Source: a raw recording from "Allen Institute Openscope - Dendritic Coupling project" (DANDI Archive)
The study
The authors image awake, head-fixed mice, free to run on a wheel, with a dual-beam two-photon mesoscope that records two depths of visual cortex at once. Mice are habituated to Gabor-patch sequences and natural movies, whose patterns are violated in later sessions. The project asks whether coupling between apical dendrites and cell bodies depends on how well visual input matches predictions.

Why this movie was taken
It is one recording of many, an excerpt not chosen for what it shows. Female mouse 698808 (Rbp4-Cre;Camk2a-tTA;Ai93), 114 days old, primary visual cortex; GCaMP6f in layer 5 pyramidal neurons brightens as calcium rises. Left: nominal 6 µm, aimed at apical dendrites. Right: nominal 350 µm, aimed at cell bodies. A bright cell can ghost at the same spot in the other panel. Sequences run throughout: four 0.3 s Gabor images, then 0.3 s blank, every 1.5 s; surprise sequences at 7.8-10.5 s and 34.9-40.6 s. Mean running speed is 0-2 cm/s. The 160 frames cover 50.12 s, each averaging three raw frames (9.5 Hz), about 0.31 s. Data are motion-corrected and denoised; contrast is fixed separately per panel, gamma 0.7. No scale; orientation may be rotated or mirrored.

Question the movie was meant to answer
Does activity in either plane change over time, and is any change related between planes or to regular and surprise sequences?

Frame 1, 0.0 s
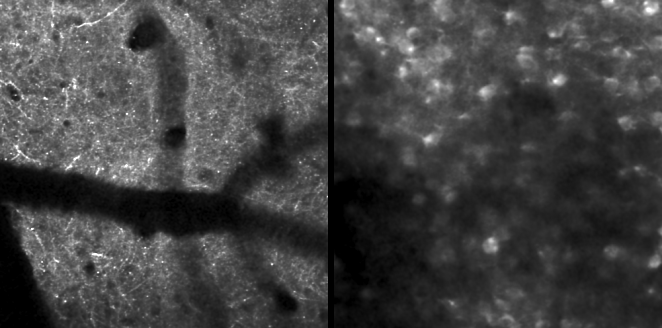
Layer 5 pyramidal neurons span the cortical depth: their cell bodies collect local and thalamic input and fire the output spikes, while their apical dendrites climb to layer 1, where, in other work, feedback from higher areas arrives. Voltage can pass both ways, as back-propagating spikes or as dendritic calcium spikes that promote bursting. The experiment asks whether this coupling changes when a learned Gabor sequence is violated. GCaMP6f reports the calcium that enters with such events, and it outlasts them by hundreds of milliseconds.

In the superficial plane, fine dendrites and bright puncta, probably small branches, spines or cross-cut processes, form a dense mesh. Pial vessels and their branches run through it dark because blood carries no indicator. In the deep plane, scattered cell bodies stand out, several as rings, as expected when GCaMP is kept out of the nucleus. The dim, cell-poor zone there is probably partly shadowed by overlying vessels, so it need not be silent.

A few somata and dendritic segments are already bright, but one frame cannot separate raised calcium from strong expression. The mouse is nearly stationary and regular sequences are running, so this is the baseline. No dendrite can yet be traced to its own soma.

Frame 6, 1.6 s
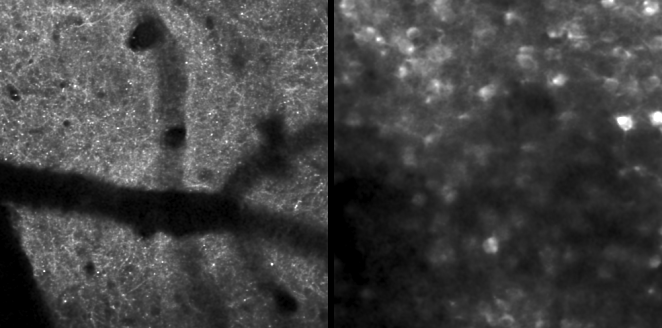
Dendritic tufts fire two brief, widespread calcium events within a second. At 0.3 s, separate branches on both sides of the large pial vessel brighten together and halve by 0.6 s. At 0.9 s a different set flares, beside the side vessel, along the pial vessel and across it, and largely fades by 1.3 s. Such synchrony suggests regenerative signals, either back-propagating spike bursts or dendritic calcium spikes, rather than scattered synaptic inputs. Both sets were already raised at 0.0 s, so the bright segments there were largely calcium rather than strong expression.

In the deep plane, a dim-zone soma flares at 0.3 s with several others; most decay over about a second, the dim-zone one more slowly. A tapered profile at the plane's border is raised at 0.0 s and peaks at 0.9 s, like the second branch set, so it is a candidate partner. These coincidences do not prove shared neurons, and the frames cannot show which compartment led. At 1.6 s, two neighbouring somata flare without a tuft event, perhaps because their tufts lie outside this field or their spikes did not invade them. All this occurs during regular sequences, so surprise is not required.

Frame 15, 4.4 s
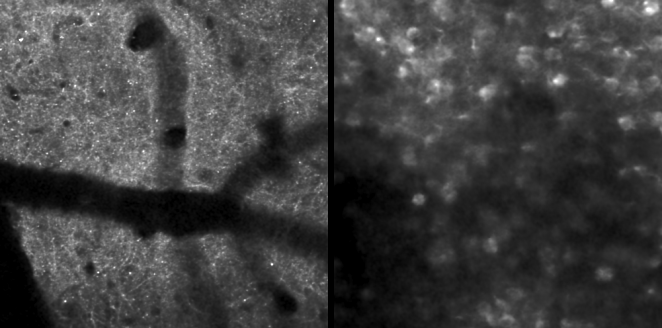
Layer 5 calcium activity stays sparse and passes from one set of compartments to another. At 2.5 s a stretch of tuft branches, already rising at 2.2 s, flares along one edge of the superficial plane and is gone by 3.2 s. A soma near the same edge of the deep plane flares at 2.5 s and fades by 3.2 s. The branches extend well beyond the soma's position, so they are not simply its ghost, and a shared neuron is plausible, though a single coincidence does not prove it.

In the deep plane, the two neighbouring somata decay from their 1.6 s flare, quickly at first and then slowly, as GCaMP6f would after a short spike burst ends. A ring-shaped soma in the dim zone rises by 3.2 s, peaks near 3.5 s and fades by 4.4 s, when another soma appears. That zone is therefore not silent. The ring-shaped soma follows the branch flare by too long for direct dendrite-to-soma spread, which takes milliseconds. A faint spot inside the pial vessel at 3.5 s matches this soma's position, so it is its ghost rather than dendritic activity. Sequences remain regular, so all this is baseline variability.

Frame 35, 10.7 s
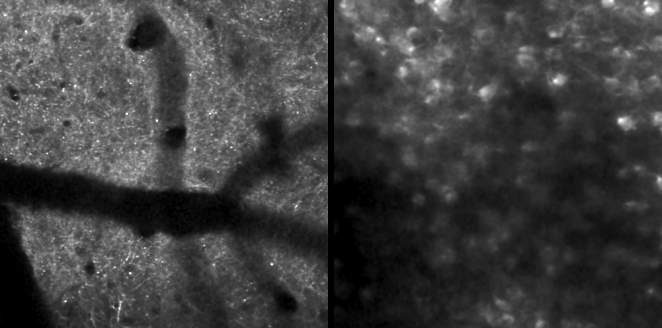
Layer 5 activity stays sparse and keeps shifting between cells, and the first surprise sequences bring no obvious population-wide response. At 4.7 s a soma flares strongly while the tuft plane stays quiet. At 5.4 s, while sequences are still regular, short branches beyond the side vessel brighten together and a soma cut by the edge of the deep plane flares. The cells lit in the dim zone at 4.4 s fade, the ring-shaped one most slowly.

From 7.2 to 7.6 s, just before the surprise window, a soma flares strongly as tuft branches on the same side brighten. The branches are elongated and offset from the soma, so they are not its ghost, but this single coincidence cannot show they belong to one neuron. The branches are dark by 7.9 s and the soma falls more slowly.

Inside the surprise window both planes are mostly quieter than average. At 9.8 s a long branch and several segments flare for one frame without a somatic partner in the deep field. At 10.4–10.7 s, as the window ends, a few somata flare, including the edge soma active at 5.4 s, this time without its earlier branches. Similar events occurred at baseline, so surprise-driven and spontaneous firing cannot yet be told apart.

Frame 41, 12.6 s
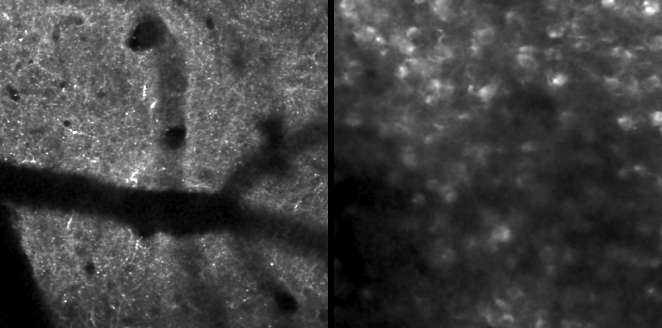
A widespread tuft event and a somatic flare coincide at 12.6 s, another clear pairing of the two planes. Separate branches on both sides of the large pial vessel brighten within one frame, while a soma in the dim zone, still at rest at 12.3 s, rises with them. The synchrony again favours a regenerative event, such as a back-propagating burst or dendritic calcium spike. The soma lies beneath the area these branches span, as expected if they share a neuron. A faint diffuse patch at the soma's own position is probably its ghost, but the branches are elongated and lie elsewhere. Still, 0.31 s frames cannot show which compartment led, and chance remains possible.

Before this, the branch lit at 10.7 s fades by 11.0 s and the somata active then decline. At 11.3 s a few segments at one edge and two small deep profiles flicker on for a single frame. A ring-shaped soma at the field's edge flares at 12.0–12.3 s without a comparable tuft event, then dims. Regular sequences resumed about 2 s before the paired event, so surprise is not its immediate trigger.

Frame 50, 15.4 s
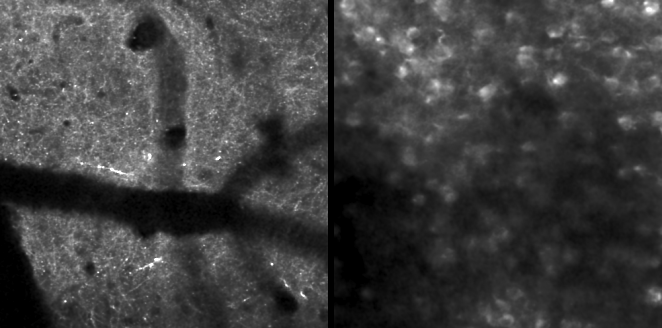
Layer 5 neurons finish one paired event and fire two more widespread tuft events. The soma and branches that rose together at 12.6 s also peak together at 12.9 s. By 13.2 s the branches have lost about three quarters of their signal and the soma about a quarter, and the soma is near rest by about 14.5 s. The shared onset and peak strengthen the pairing, while the slower somatic decay fits the slower kinetics reported for somata than dendrites of these cells [PMC6974354].

At 13.6 s, different branches on both sides of the large pial vessel brighten together, stay lit at 13.9 s and are gone by 14.2 s. An edge soma flares at 13.6 s, is brighter at 13.9 s and then falls, matching this time course. However, the same soma flared as strongly at 12.0 s while these branches stayed dark, so it is a weak candidate for their owner. Another set of branches lights at 15.1 s and strengthens by 15.4 s together with a soma near a corner, probably another neuron's tuft; the coincidence does not establish a shared cell.

These two onsets are about one sequence period apart, but two events cannot show stimulus locking. All occur during regular sequences.

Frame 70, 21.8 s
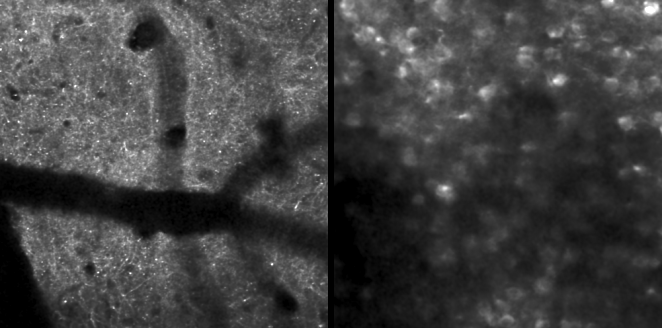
The layer 5 network enters a quieter stretch in the superficial plane, while individual somata keep taking turns. The tuft lit at 15.4 s is dark by 16.1 s, and its possible partner, the corner soma, fades over the same second. That soma flares again, more weakly, at 16.7 s while the branches stay dark, so its weaker firing, if it owns them, does not fill the tuft. Other somata brighten between 16.1 and 18.0 s, the strongest at the deep plane's edge, with little tuft activity.

At 19.2 s, short branches brighten together on one side of the field and are dark by 19.9 s. Two somata near the same edge only begin to rise at 19.5 s and peak at 19.9 s, when the branches are already gone. A lag of two frames is too long for direct dendrite-to-soma spread, so these are probably different neurons, or a soma that fired again. One small segment near the pial vessel's branch is bright from 18.6 to 21.8 s, from either prolonged or repeated activity.

At 21.8 s a soma in the dim zone brightens strongly and a fainter one appears, with only one short segment lit in the tuft plane. Somatic firing therefore need not fill visible tufts. Sequences remain regular throughout.

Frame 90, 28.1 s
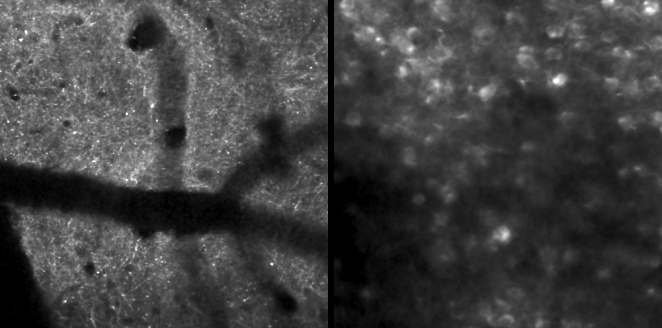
Layer 5 tuft and somatic calcium rise together twice in this stretch, and one of these pairings repeats an earlier one. At 27.7 s, branches beside the side vessel and on both sides of the large pial vessel brighten within one frame as a dim-zone soma flares. They are much the same branches, and the same soma, that fired together at 12.6–12.9 s. Such repetition makes a shared neuron, with spikes invading its tuft or a dendritic spike driving a burst, considerably more likely than chance. Both remain raised at 28.1 s, the soma more strongly, and the frames cannot show which led.

The soma that brightened at 21.8 s peaks at 22.1 s and decays to a dim ring by about 24 s. At 24.3 s two somata on opposite sides flare while the tuft plane is quiet. From 25.2 to 25.5 s a persistently bright soma flares, with a thin process, probably part of its apical dendrite, lighting with it. Branches along one edge of the tuft plane and beyond the side vessel rise and peak in the same frames, then fade faster than the soma, so this too is a plausible pair. At 26.8 s, segments beside the side vessel flicker as another dim-zone soma brightens. All sequences here are regular.

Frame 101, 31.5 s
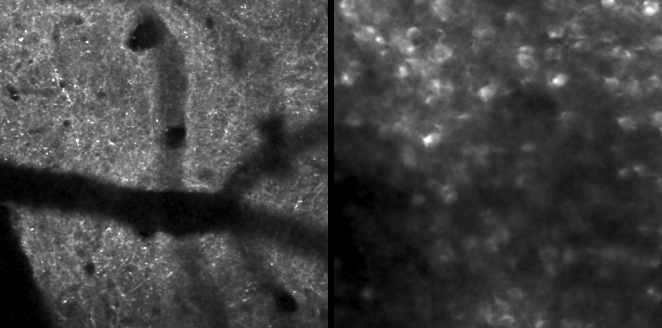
Layer 5 calcium events keep moving between different dendrites and somata, with variable coupling between planes. The dim-zone soma active at 28.1 s loses most of its signal by 28.7 s and then declines slowly, while its putative branches fade, consistent with a short burst ending.

At 29.3 s, branches clustered near one corner of the tuft plane flare, and remain bright at 29.6 s. A small, flattened profile beside the persistently bright soma peaks at 29.6 s; it could be a process or part of a cell body, so this is a weak pairing. At 30.3 s, a different long branch and a segment at the field's edge light up with no obvious somatic partner, then are dark by 30.9 s. That fits a local dendritic spike, or a neuron whose soma lies outside the deep field.

At 31.5 s, a soma bordering the dim zone and another at the field's edge flare as branches on the same side brighten. The branches are offset from both somata, arguing against ghosts, but do not reveal which cell, if either, owns them. Sequences remain regular.

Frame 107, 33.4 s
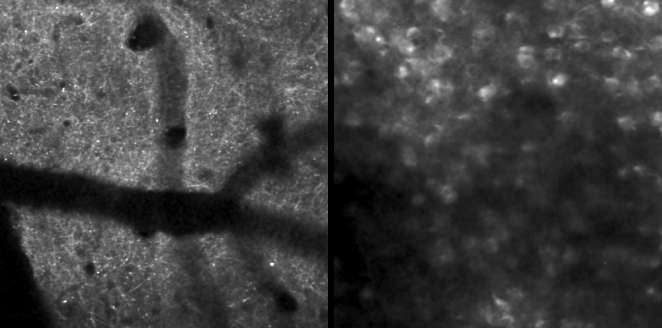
Layer 5 dendrites and somata fire two brief, roughly paired events within a second. The edge soma, the soma bordering the dim zone and the branches lit at 31.5 s stay bright or strengthen at 31.8 s, when a profile beside the border soma also brightens and branches appear across the large pial vessel. The branches are gone by 32.2 s while the border soma fades more slowly, again fitting faster calcium clearance from thin branches. At 32.5 s, a different cluster of branches and an offset soma at the same side of the field flare together, with a weaker dim-zone soma. The branches dim by 32.8 s, ahead of the edge soma. Shared neurons remain possible but unproven.

At 32.8 s, a tapered deep profile flares, with scattered puncta but no widespread tuft event, then declines. One superficial punctum stays bright through 33.4 s, perhaps prolonged calcium in a spine or cross-cut process; nothing brightens at its position in the deep plane. Surprise has not yet begun, so this is further baseline activity.

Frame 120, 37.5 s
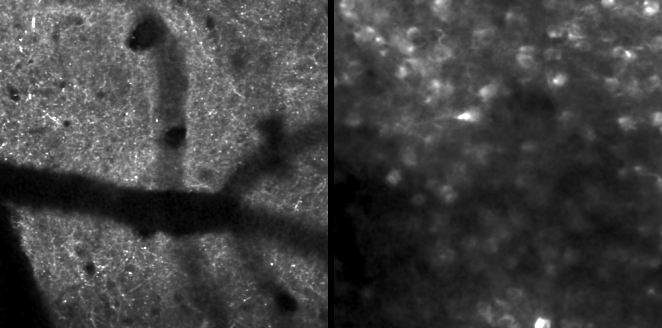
Layer 5 somata take turns firing as the second surprise window opens, but the tufts do not join until 37.2 s. In the last regular sequences, a dim-zone soma, the one that flared at 21.8 s, flares at 34.0 s and falls back by 34.7 s. At 35.3 s, about 0.4 s into the window, a ring-shaped soma and two near the opposite edge flare, and the same dim-zone soma fires again at 35.6 s. All largely subside by 36.3 s, when two others light up. One of these declines by 36.9 s as a dim neighbour appears. The superficial plane stays quiet in every frame through this, so these bursts either did not invade the sampled tufts or belong to neurons whose tufts lie elsewhere. The dim-zone soma has now flared three times without a tuft event.

At 37.2 s, scattered branches on both sides of the side vessel brighten along with an elongated soma and an edge soma, and all stay bright at 37.5 s. The positions argue against ghosts, but shared neurons remain unproven. Somatic flares seem frequent here, perhaps surprise-related, yet baseline at 31.5–32.8 s was similarly busy.

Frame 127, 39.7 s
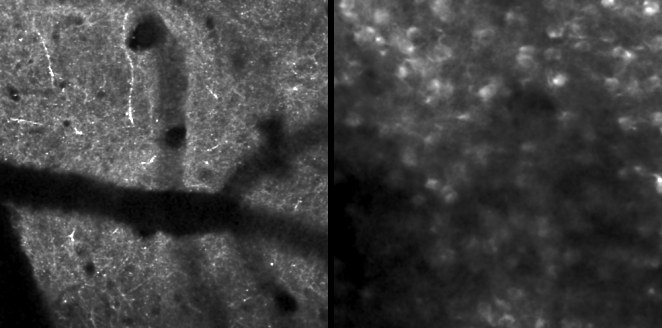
Layer 5 dendrites become more active late in the surprise window, ending in a widespread tuft event at 39.7 s. The elongated and edge somata lit at 37.2–37.5 s fade by about 38.5 s, mostly within the first 0.6 s, as after short bursts.

At 37.8 s, a long branch beside the side vessel and an offset soma on the same side flare together. The branch dims at 38.1 s and is gone by 38.5 s, while the soma fades more slowly, so a shared neuron is plausible. A branch across the large pial vessel peaks a frame or two later. Short segments beyond the side vessel, among those lit at 5.4 s, glow again at 38.1–38.8 s and at 39.7 s, and the edge soma that flared with them at 5.4 s is bright both times. That recurrence makes it a candidate owner. At 38.8 s a further scatter of branches and another soma flicker on together.

At 39.7 s, long branches on both sides of the side vessel and across the pial vessel light within one frame, again suggesting a regenerative event. A dim-zone soma peaks earlier, at 39.4 s, and is already falling, making it a weak partner. Similar tuft events occurred at baseline, so surprise is not shown to be the cause.

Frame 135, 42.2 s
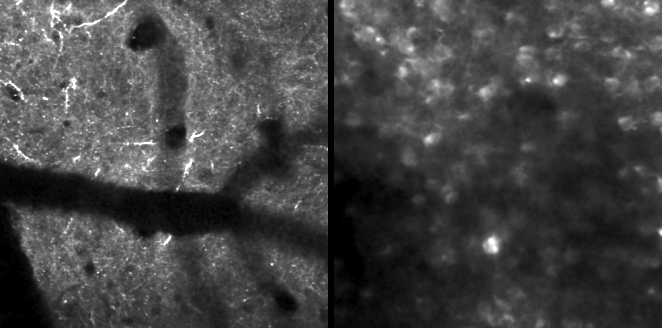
Layer 5 dendrites fire the broadest tuft event so far at 42.2 s, after regular sequences have resumed, and several somata flare with it. Most of the lit branches repeat the 0.3 s event, and the dim-zone soma that flared then flares again, which makes a shared neuron likely. About a third of the lit area is new. Some of it repeats the corner branches of 29.3–29.6 s, and the flattened profile active then is bright too; another set lies around the side vessel's lower end and begins faintly at 41.9 s. The border soma and an edge profile rise as well. The event is therefore probably several tufts firing together rather than one cell's wider invasion.

The 39.7 s tuft brightens further at 40.0 s, when a dim-zone soma flares with a matching time course, a better candidate than the one noted earlier. As both fade, another branch set and a neighbouring soma light at 40.3–40.7 s. At 41.3–41.6 s the segments beyond the side vessel, lit at 5.4 and 38.1 s, glow again, and the edge soma flares with them once more.

The broad event begins about 1.6 s after the surprise window, so surprise is unlikely to be its direct trigger.

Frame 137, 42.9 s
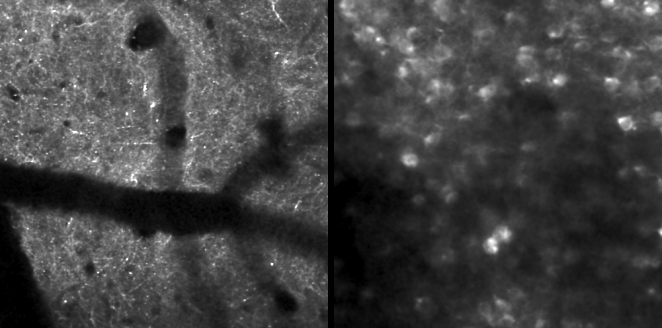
Layer 5 activity passes from the broad tuft event to a second neuron beside the first. The tuft holds much of its brightness at 42.6 s, then most branches drop back into the mesh by 42.9 s. The dim-zone soma also stays bright at 42.6 s and is still well above rest at 42.9 s, while the border soma has dimmed. This again fits faster calcium clearance from thin branches, although continued somatic spiking would look the same.

At 42.9 s, a soma touching the dim-zone cell flares as short segments beside the side vessel and across the large pial vessel brighten. These are the branches that accompanied this same soma at 12.6–12.9 and 27.7 s. It is their third joint event, strong support for one neuron's soma and tuft, here with a weaker tuft signal than the first time. Two touching somata thus fire within a second, each with its own set of branches. A long branch at a distant edge also lights, as does a soma near the dim zone's border with a similar time course, and a soma across the field begins to rise. Sequences are regular, so surprise is not needed for such clustered firing.

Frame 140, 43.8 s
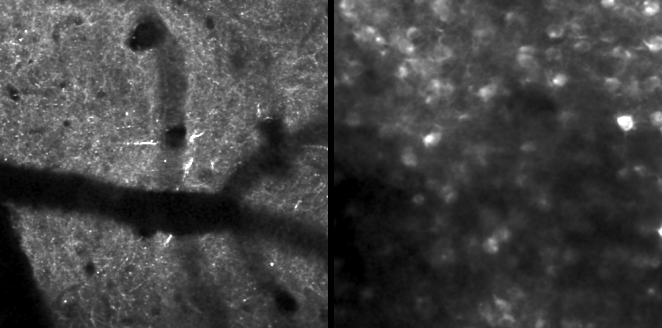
Layer 5 activity moves to a new group of cells, and the sampled tuft again brightens alongside somata. The touching dim-zone somata lose part of their signal by 43.2 s and then decline steadily, as after short bursts, while the long branch at the distant edge lasts until 43.2 s and is gone by 43.5 s.

A soma across the field, one of the neighbouring pair that flared at 1.6 s, has risen since 42.9 s and is bright at 43.5 and 43.8 s. No sampled branch follows this slow rise. Branches around the lower end of the side vessel begin to rise at 43.5 s and flare at 43.8 s, with a segment across the large pial vessel. They are much the same set that joined the broad event at 42.2 s. A soma on the dim zone's border and an edge profile both dip between the two events and peak again with the tuft, so both are candidates. The border soma, however, flared strongly at 31.5–31.8 s without these branches, which weakens its case. The branches are offset from both, so they are not ghosts, but ownership remains unproven. Sequences are still regular.

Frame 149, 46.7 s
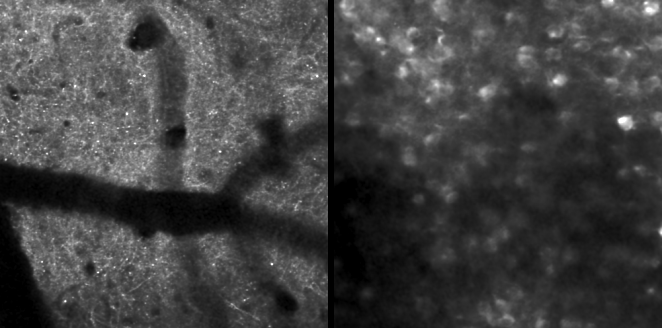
The same layer 5 tuft branches fire again, and an edge profile now tracks them better than the border soma does. The branches around the side vessel's lower end dim from 44.1 s and are nearly gone by 44.8 s. Much of the same set, including a segment across the large pial vessel, lights again at 45.1–45.4 s and fades by 45.7 s. With 42.2 and 43.8 s this is the set's third event, suggesting one neuron's tuft, or a group that fires together. The border soma only declines through the 45.1 s event, whereas the edge profile, cut by the field's border, rises with all three.

The soma across the field is near its lowest at 45.4 s, peaks at 46.0 s and has halved by 46.7 s, as after a new burst. Different branches, around the side vessel's upper end, follow this time course, but its earlier flares lacked them, so the pairing is weak. At 45.7 s one of the touching dim-zone somata, seen three times with its branches, flares at less than half its earlier size and no branches light; small bursts may fail to fill the tuft. At 46.7 s another branch appears near the field's edge.

The repeated tuft events are about one sequence period apart, too few to show stimulus locking.

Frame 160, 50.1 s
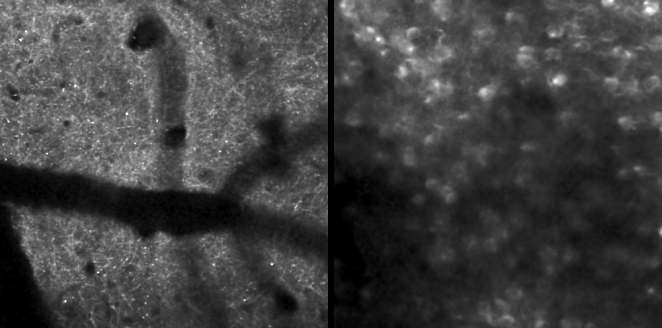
Two touching layer 5 somata fire in turn in the dim zone, and only the second does so with a tuft event, before both planes quieten. One soma brightens moderately at 47.3 s with no tuft response, as in its flares at 21.8, 34.0 and 35.6 s, so its tuft probably lies outside the field. Its neighbour flares strongly at 47.9 s, when several branches beyond the side vessel light up. The branches are dark by 48.5 s, while the soma is much dimmer but still fading, again fitting faster calcium clearance from thin branches. They are offset from the soma, so they are not its ghost. The same soma flared about half as strongly at 39.4 s without them, which either weakens the pairing or means that only stronger bursts fill this tuft.

The edge branch and a bright soma on the same side at 46.7 s both fade by 47.3–47.9 s, but that soma had been bright since 45.7 s, so they match poorly. The edge profile rises again near 46.9 and 48.2 s, now without the branches it accompanied, keeping roughly the sequence period.

From 48.9 s no large event appears, although regular sequences continue. Across the movie, somatic and tuft activity often coincide, but similar events occur with and without surprise, so this excerpt shows no clear surprise effect.

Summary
Layer 5 pyramidal neurons collect input at their cell bodies and at apical tufts in layer 1, and spikes or dendritic calcium spikes can pass between the two. GCaMP6f shows these as calcium transients. Against a stable mesh of dendrites and dim somata, small groups of compartments took turns firing for 50 s. Branches on both sides of the large pial vessel lit almost together at 0.3, 0.9, 12.6, 13.6, 27.7, 39.7 and 42.2 s, suggesting regenerative tuft events. Several branch sets fired more than once: the 0.3 s set again at 42.2 s, the 12.6 s set at 27.7 and 42.9 s, and a set beside the side vessel's lower end at 42.2, 43.8 and 45.1 s. The 42.2 s event, the broadest, probably combined several tufts. Somata also flared without an obvious tuft event (1.6, 4.7, 34.0, 35.6 s), and branches lit without a clear soma (9.8, 30.3 s). Most events faded within about a second. Activity continued through both surprise windows (7.8–10.5 and 34.9–40.6 s), and both planes were quiet at the end.

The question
The movie answers this partly. Activity clearly changes in both planes: compare 42.2 s with 50.1 s. The planes are related: overall tuft and somatic activity rise and fall together (correlation 0.5 with no delay, above the 0.3 reached when one plane is shifted in time), also after ghost positions are excluded. The relation is strongest for particular pairs that recur: one dim-zone soma with its branches at 0.3 and 42.2 s, the soma touching it with another set at 12.6, 27.7 and 42.9 s, and an edge soma with short segments at 5.4, 38.1, 39.7 and 41.3 s. The 0.31 s frames cannot show which compartment leads. No surprise effect is shown: both planes were quieter than average in the first window and busier in the second, and about a third of arbitrary time shifts give as large a difference. Two windows cannot exclude a modest effect. Activity as a whole did not follow the sequence rhythm.

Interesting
1. Two touching somata may each be matched to their own tuft. Each fires with its own branch set, twice for one and three times for the other, even when both fire within a second (42.2 and 42.9 s). Confidence: moderate to high. Test: correlate traces over the full session and trace the trunks in a z-stack.

2. Coupling may depend on burst size. The second of these somata fired once at less than half strength (45.7 s), and another at about half strength (39.4 against 47.9 s), without the branches that light in larger flares. In other recordings of these cells about 40% of somatic events attenuate before the distal tuft, mostly small ones, whereas very few tuft events lack a somatic one [PMC6974354]. Confidence: low to moderate, from two cells. Test: evoke known spike numbers while imaging whole tufts.

3. Somatic flares outlast their branches (12.9–14.5, 47.9–48.5 s) although both peak together. Slower somatic kinetics, also reported elsewhere [PMC6974354], or continued somatic spiking could explain this. Confidence: high for the pattern, low for the cause. Test: somatic recording with fast imaging of one labelled neuron.

4. One profile at the deep plane's edge rises five times from 42.2 to 48.2 s, about one sequence period apart, the first three with the same branches. It may follow one image of the sequence, but it was silent during most others. Confidence: low. Test: average its activity over all sequences in the session.

